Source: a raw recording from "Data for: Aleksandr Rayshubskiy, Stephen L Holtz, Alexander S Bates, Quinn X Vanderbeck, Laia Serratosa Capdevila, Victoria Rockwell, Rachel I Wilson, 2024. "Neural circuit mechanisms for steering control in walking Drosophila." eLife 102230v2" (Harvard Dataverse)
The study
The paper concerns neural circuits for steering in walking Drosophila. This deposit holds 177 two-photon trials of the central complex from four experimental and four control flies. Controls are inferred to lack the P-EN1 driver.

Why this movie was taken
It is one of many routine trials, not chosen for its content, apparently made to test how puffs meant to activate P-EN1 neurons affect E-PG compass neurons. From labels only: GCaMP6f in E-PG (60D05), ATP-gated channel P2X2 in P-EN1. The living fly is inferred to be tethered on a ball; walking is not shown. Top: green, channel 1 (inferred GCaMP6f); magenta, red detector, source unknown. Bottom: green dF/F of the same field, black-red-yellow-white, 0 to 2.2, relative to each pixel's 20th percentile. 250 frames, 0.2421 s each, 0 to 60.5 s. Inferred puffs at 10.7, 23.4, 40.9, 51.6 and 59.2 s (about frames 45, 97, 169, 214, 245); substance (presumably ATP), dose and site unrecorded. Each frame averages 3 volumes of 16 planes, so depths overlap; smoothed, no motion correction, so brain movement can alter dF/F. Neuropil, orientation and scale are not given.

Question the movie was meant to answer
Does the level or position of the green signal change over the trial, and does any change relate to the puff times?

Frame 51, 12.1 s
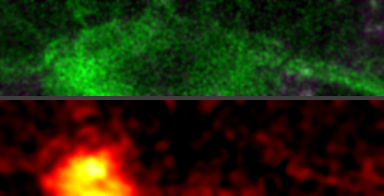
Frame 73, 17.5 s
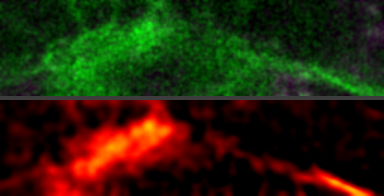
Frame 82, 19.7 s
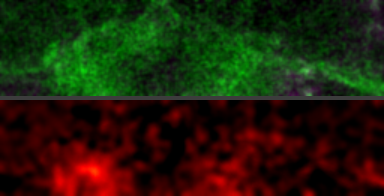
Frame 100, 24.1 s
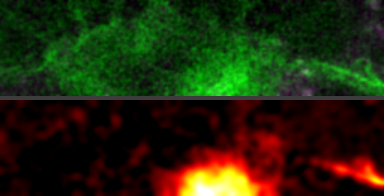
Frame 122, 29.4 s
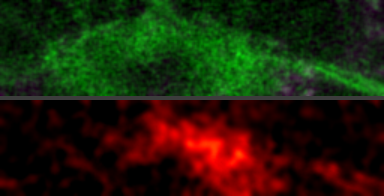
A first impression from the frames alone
Puffs recruit E-PG activity at one fixed ring location, whatever the bump's starting position. Frames and notes: after all five inferred puffs, calcium rises in the low arbor and peaks 0.7 to 1.0 s later. The bump beforehand was weak (puff 1), in the far limb (2, 4, 5), or diffuse at the top (3). Established knowledge: uniform or one-sided P-EN drive would be expected to push the bump by an offset from its current position, so the endpoint should depend on the start. Inference: a fixed endpoint looks more like a reset of the attractor, as if ATP reached only the P-EN1 cells feeding a few wedges. A stereotyped startle turn would rotate the bump by a similar angle and should not give the same endpoint. Puff times are inferred, and part of the ring may lie below the field.

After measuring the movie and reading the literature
Each puff pulls compass activity toward one region
After each of 12 drug puffs in two flies, the compass neurons brightened at the bottom of their ring and in 11 the activity landed in that lower half, but the exact spot varied, one control fly also brightened a little, and the paper's Methods already say the activity tends to jump to the same place.

The fly's compass is a ring of E-PG neurons carrying one patch of activity, the bump. The first reader saw activity in the low arbor after each inferred puff and read it as a reset to one fixed place, whatever the start.

What the movies cannot show comes first. Seven of eight fly 19 starts lie on the same limb, so independence from the start is hardly tested. Walking, P-EN1 activity and pipette position are not in the files. The ring's bottom is cut off, so angles shift by tens of degrees with the chosen centre. Averaging planes, and a hidden lower ring, could make different landings look alike or one landing look scattered. They do not create the brightening, which survives registration and occurs with almost no displacement.

The brightening is real: 5 of 5 puffs here, 12 of 12 in three movies from two experimental flies, within 0.24-0.5 s. It is larger than in control puffs (p < 0.0001, puffs pooled). Control fly 02 shows none. Control fly 04 shows a smaller rise after 8 of 10 puffs (p = 0.0025), so some of the effect may not need P-EN1.

Eleven of 12 experimental landings fall in the lower half, where start-matched non-puff moments go 0-35% of the time. Fly 19 carries this (8 of 8); fly 23 alone (3 of 4) is not significant. Bumps go down from either side, so a constant added angle is unlikely.

'One fixed location' is too strong. Landings in the main movie span about 100 degrees, and post-puff images are not significantly more alike than random ones in any experimental movie. One fly 23 puff went up instead. Fixed target beats fixed shift in only 8 of 12 puffs. A full-width bottom band failed to separate experimental flies from controls; the narrower box that does was chosen afterwards, to match the place the reader named.

The likely cause, inferred, is ATP exciting the same P-EN1 cells each time. The source paper puffed ATP near bridge glomerulus 4 and says 'in a given experiment, we noticed that the bump tended to jump to the same location in every trial', then timed puffs by hand for large jumps. That selection also makes starts lie away from the target.

So this is an overstated rediscovery of a remark in the paper's Methods. The passages I read do not plot landing against start, and the earlier work they cite could not be opened. A partial pull that remembers the start remains possible but untestable here.

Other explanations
Constant added angle: about 7%. For: fly 19 starts are so alike that target and shift nearly coincide; in trial 17 alone the shift is as concentrated as the landing (0.94 vs 0.92). Against: shift sign reverses with start in both flies.
Startle turn or puff effect without P-EN1: about 8% as the main cause, likely a minor part. For: fly 04 brightens after puffs (p = 0.0025); walking not shown. Against: none in fly 02; experimental rises exceed fly 04 (p = 0.0002).
Usual resting place: about 5%. For: fly 19 rests low right in the no-puff movie; fly 04's low landings are wholly this. Against: start-matched non-puff times land low only 0-35% in the experimental movies.
Motion or clipped field edge: about 5% as the cause of the rise, but very likely distorts the angles. Against as cause: effect without displacement and after registration.
Experimenter timing: the authors timed puffs by hand for large jumps, so starts are selected; probably contributes to the look of start-independence.

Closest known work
Nearest opened: PMC12279373, the source. Same data, same manipulation, and the same claim in words. Left as new: only the numbers here (scatter of about 100 deg, 11 of 12 low landings, one exception, a small control-fly rise), which are too limited to stand as a finding.
Green et al. 2019, cited there as the procedure and earlier bump jumps, and Green et al. 2017: ids tried from memory (PMC6688177, PMC6320684) were not in the open collection; not read. A landing set by the stimulated glomerulus is recalled from them, untested.
PMC5440168 (passages): P-EN to E-PG functional connectivity by CsChrimson; no landing position in passages seen.
PMC10881397 (passages): ATP/P2X2 at the bridge in PFL2 cells; no E-PG landing in passages seen.
PMC10881393 (passages): nothing relevant.

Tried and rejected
Image-likeness across puffs: not significant in the three experimental movies, significant in control fly 04. Full-width bottom band: positive in fly 19, negative in fly 23, no experimental-control difference; it mixes in limbs that dim as the bump leaves. A wider box above the edge also falls in fly 23 (-0.09). Landing concentration: pooled R 0.75, p = 0.006, but control fly 04 is higher (R 0.90, p = 0.026). Rise in peak: experimental p = 0.004-0.012, but control fly 04 p = 0.040. Ring-centre shifts move angles by tens of degrees; main R 0.50-0.84, fly 23 R 0.17-0.63 and its peak rise vanishes in most settings without the lowest rows. Start-landing correlation: fly 19 -0.74, p = 0.018, from few distinct starts; pooled -0.45, p = 0.15. Red-channel puff transient: none consistent. Puffs are treated as independent although there are only 2 flies per group. A check failed; rerun as 37.

